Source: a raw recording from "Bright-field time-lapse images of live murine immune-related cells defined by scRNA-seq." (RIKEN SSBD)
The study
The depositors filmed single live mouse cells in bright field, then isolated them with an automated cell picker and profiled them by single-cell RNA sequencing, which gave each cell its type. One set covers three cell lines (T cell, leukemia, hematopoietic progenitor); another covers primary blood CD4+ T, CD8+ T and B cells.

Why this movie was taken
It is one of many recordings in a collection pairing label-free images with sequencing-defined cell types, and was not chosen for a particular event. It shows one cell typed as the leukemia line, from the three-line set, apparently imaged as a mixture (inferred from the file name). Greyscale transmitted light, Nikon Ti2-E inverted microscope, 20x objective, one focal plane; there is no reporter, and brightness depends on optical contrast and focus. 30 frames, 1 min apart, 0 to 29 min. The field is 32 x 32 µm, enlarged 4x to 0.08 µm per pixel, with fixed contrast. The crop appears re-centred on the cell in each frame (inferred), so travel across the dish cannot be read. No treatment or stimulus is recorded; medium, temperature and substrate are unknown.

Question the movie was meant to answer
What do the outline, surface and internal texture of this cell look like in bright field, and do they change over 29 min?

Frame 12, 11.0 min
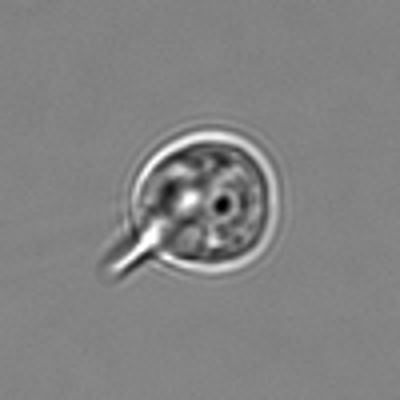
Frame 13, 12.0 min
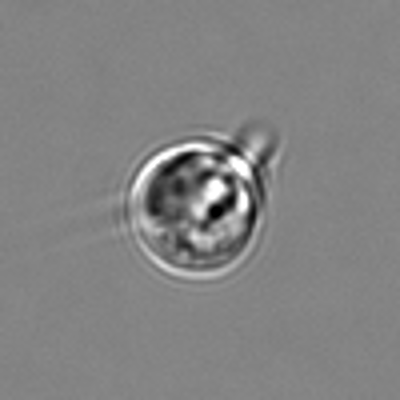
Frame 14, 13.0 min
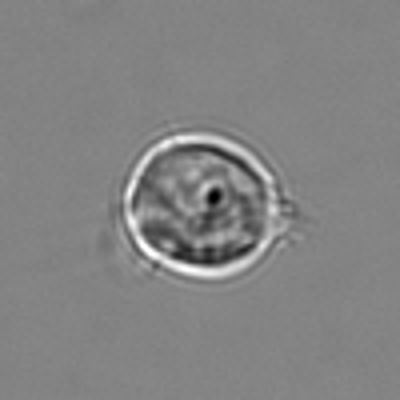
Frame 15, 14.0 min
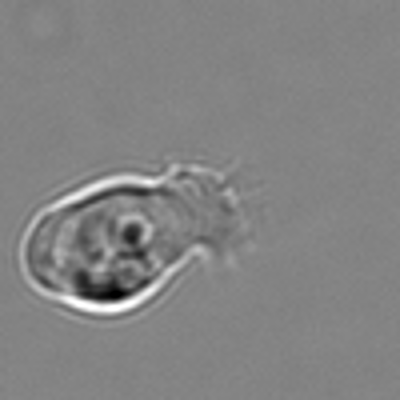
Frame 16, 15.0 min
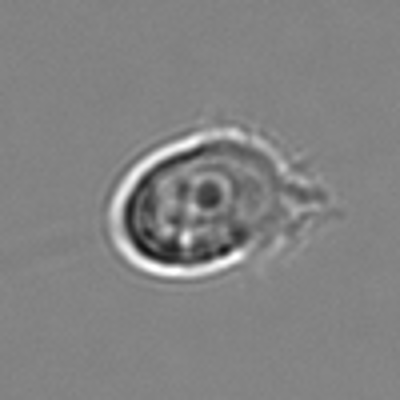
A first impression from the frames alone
The cell slides back along the line of its own trailing strand. Seen: after crawling out, the cell rounds at 11-13 min and moves about 18 µm back by 21 min, parallel to a strand that keeps one line on the dish. A shorter slip of about 4 µm toward the strand recurs at 26 min, when the strand is clearer and the rear becomes a cone. A 5 min back-step also goes toward the tail. Known: membrane tethers and retraction fibres can carry tension. Inference: an elastic tether reels in a weakly held cell. Crawling on its own footprint, or drift that happens to share the axis, could also do this.

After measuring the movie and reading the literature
Leukemia cell slides back along its trailing strand
One of six filmed cells, a crawling mouse leukemia cell with a thin straight strand at its rear, moved about 20 micrometres back along that strand in 14 minutes; whether the strand pulled it was not tested.

One leukemia cell of six movies examined crawled out for 7 min, then went back about 20 um by 21 min along the line of a thin strand at its rear. Eleven of the 14 return steps were backward. The same steps in random order give so large a setback on that axis in 1.6% of trials; as the episode was chosen by eye, that is modest support that it is more than wandering. The crop hides travel, but the background pattern registers within 0.3 um, so re-centring did not create the movement. Stage drift under an optics-fixed pattern is unlikely, since a debris ring and the strand's geometry stay put. Enlargement cannot create it; one focal plane and one-minute sampling limit how much of the strand is seen.

What the strand does is less settled. Over the whole movie it changes from -28 to about -9 degrees as the cell shifts sideways, and lines from 26 frames pass a common region better than one fixed line would allow (0.43 against 1.17 um). That suits a link between the cell and a far point. During the slide itself the strand keeps one line, where a fixed line fits as well or better, so the slide frames alone cannot tell a taut tether from a passive track. The anchor was not located.

The pull is untested. Nothing was cut, no force was measured and the uncropped field is absent. Measurements against an elastic pull: speed did not fall as the cell came closer; over all frames the relation of step to length is no stronger than shuffling gives; protrusions point away from the strand as often outside the return (12 of 16 frames) as during it (12 of 14), so they mark a stable front and not a pull; and a leukemia cell that seems to trail strands advanced 83 um without turning. A tether with near-constant force would still fit, and so would crawling back. I favour the tether only narrowly, at about 45%. A cell on the same plate moved the other way in x, which argues against flow only if they were filmed together.

The record reports none of this and no paper was found. Nearest in print are leukocyte tethers and their slow retraction and rear adhesions holding back T cells. What remains is a single free-crawling cell retracing its path along its strand: a new case of a known kind, to be settled by cutting the strand.

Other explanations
1. Active crawling back along its own track, strand passive: about 33%. For: steady speed; static line during the slide; brief protrusions toward the tail at 11 and 19 min. Against: most protrusion faces away from the motion.

2. Medium flow or convection moving a loosely held cell: about 13%. For: steady speed. Against: motion stays on the strand axis. On the same plate, plate16_86 moves +x,+y at 11-15 min while this cell moves -x; by eye, out-of-focus debris there at 9-14 min shifts in the crop roughly opposite to the cell's step, as static debris would. Both count only if the recordings were simultaneous, which is not recorded.

3. Stage drift or registration: about 5%. For: mottle could belong to the optics (comparison across plates inconclusive). Against: ring static; early and late pivots differ by about 3 um, against a 20 um slide.

4. Scratch or fibre on the dish: about 4%. For: one line at 6-22 min; a faint collinear streak ahead of the cell. Against: the rear strand changes angle over the movie; the streak has the contrast of nearby mottle and is lost on mottle subtraction.

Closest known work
Nearest opened: PMC8230032 (passages read), review of neutrophil tethers up to about 20 um; even long ones retract given time. Same: leukocyte, anchored rear tether. Differs: pulled by flow or instruments. Left as new: a freely crawling leukemia cell retracing 20 um along such a strand, in one cell, cause untested.

PMC2994845 (passages read): calpain-inhibited T cells grow thin LFA-1 rear extensions until tension ruptures them. Same: rear attachment restrains a crawling cell. Differs: inhibitor; cell then goes forward.

PMC3656870 (passages read): THP-1 tethers on VCAM-1 with a force plateau. Same: leukemia line. Differs: AFM, no motility.

PMC6414652 (passages read): slingshot migration, citing Chen's fibroblast recoil after rear detachment. Same: stored tension moves the cell. Differs: forward, matrix fibres.

PMC4848558 (passages read): monocytes with elongated tails under ROCK inhibition; no pull-back in those passages.

PMC10165398 and PMC9786993 (not opened, abstracts only): rounding with retraction fibres; retraction fibres and migrasomes.

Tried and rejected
Protrusion away from the strand as a sign of pulling: dropped, same share outside the return. Pivot as evidence during the slide: dropped, a fixed line fits as well or better at 6-22 min. Spring-like slowing: not found. Second fibre ahead of the cell: fixed mottle. Anchor position: not resolvable. Strand detector in plate13_62: contaminated by the cell halo, not counted. Mottle matching across plates: no match, inconclusive. First-pass tracks of plate11_57 and plate16_86: inconsistent or incomplete, replaced by consecutive steps.

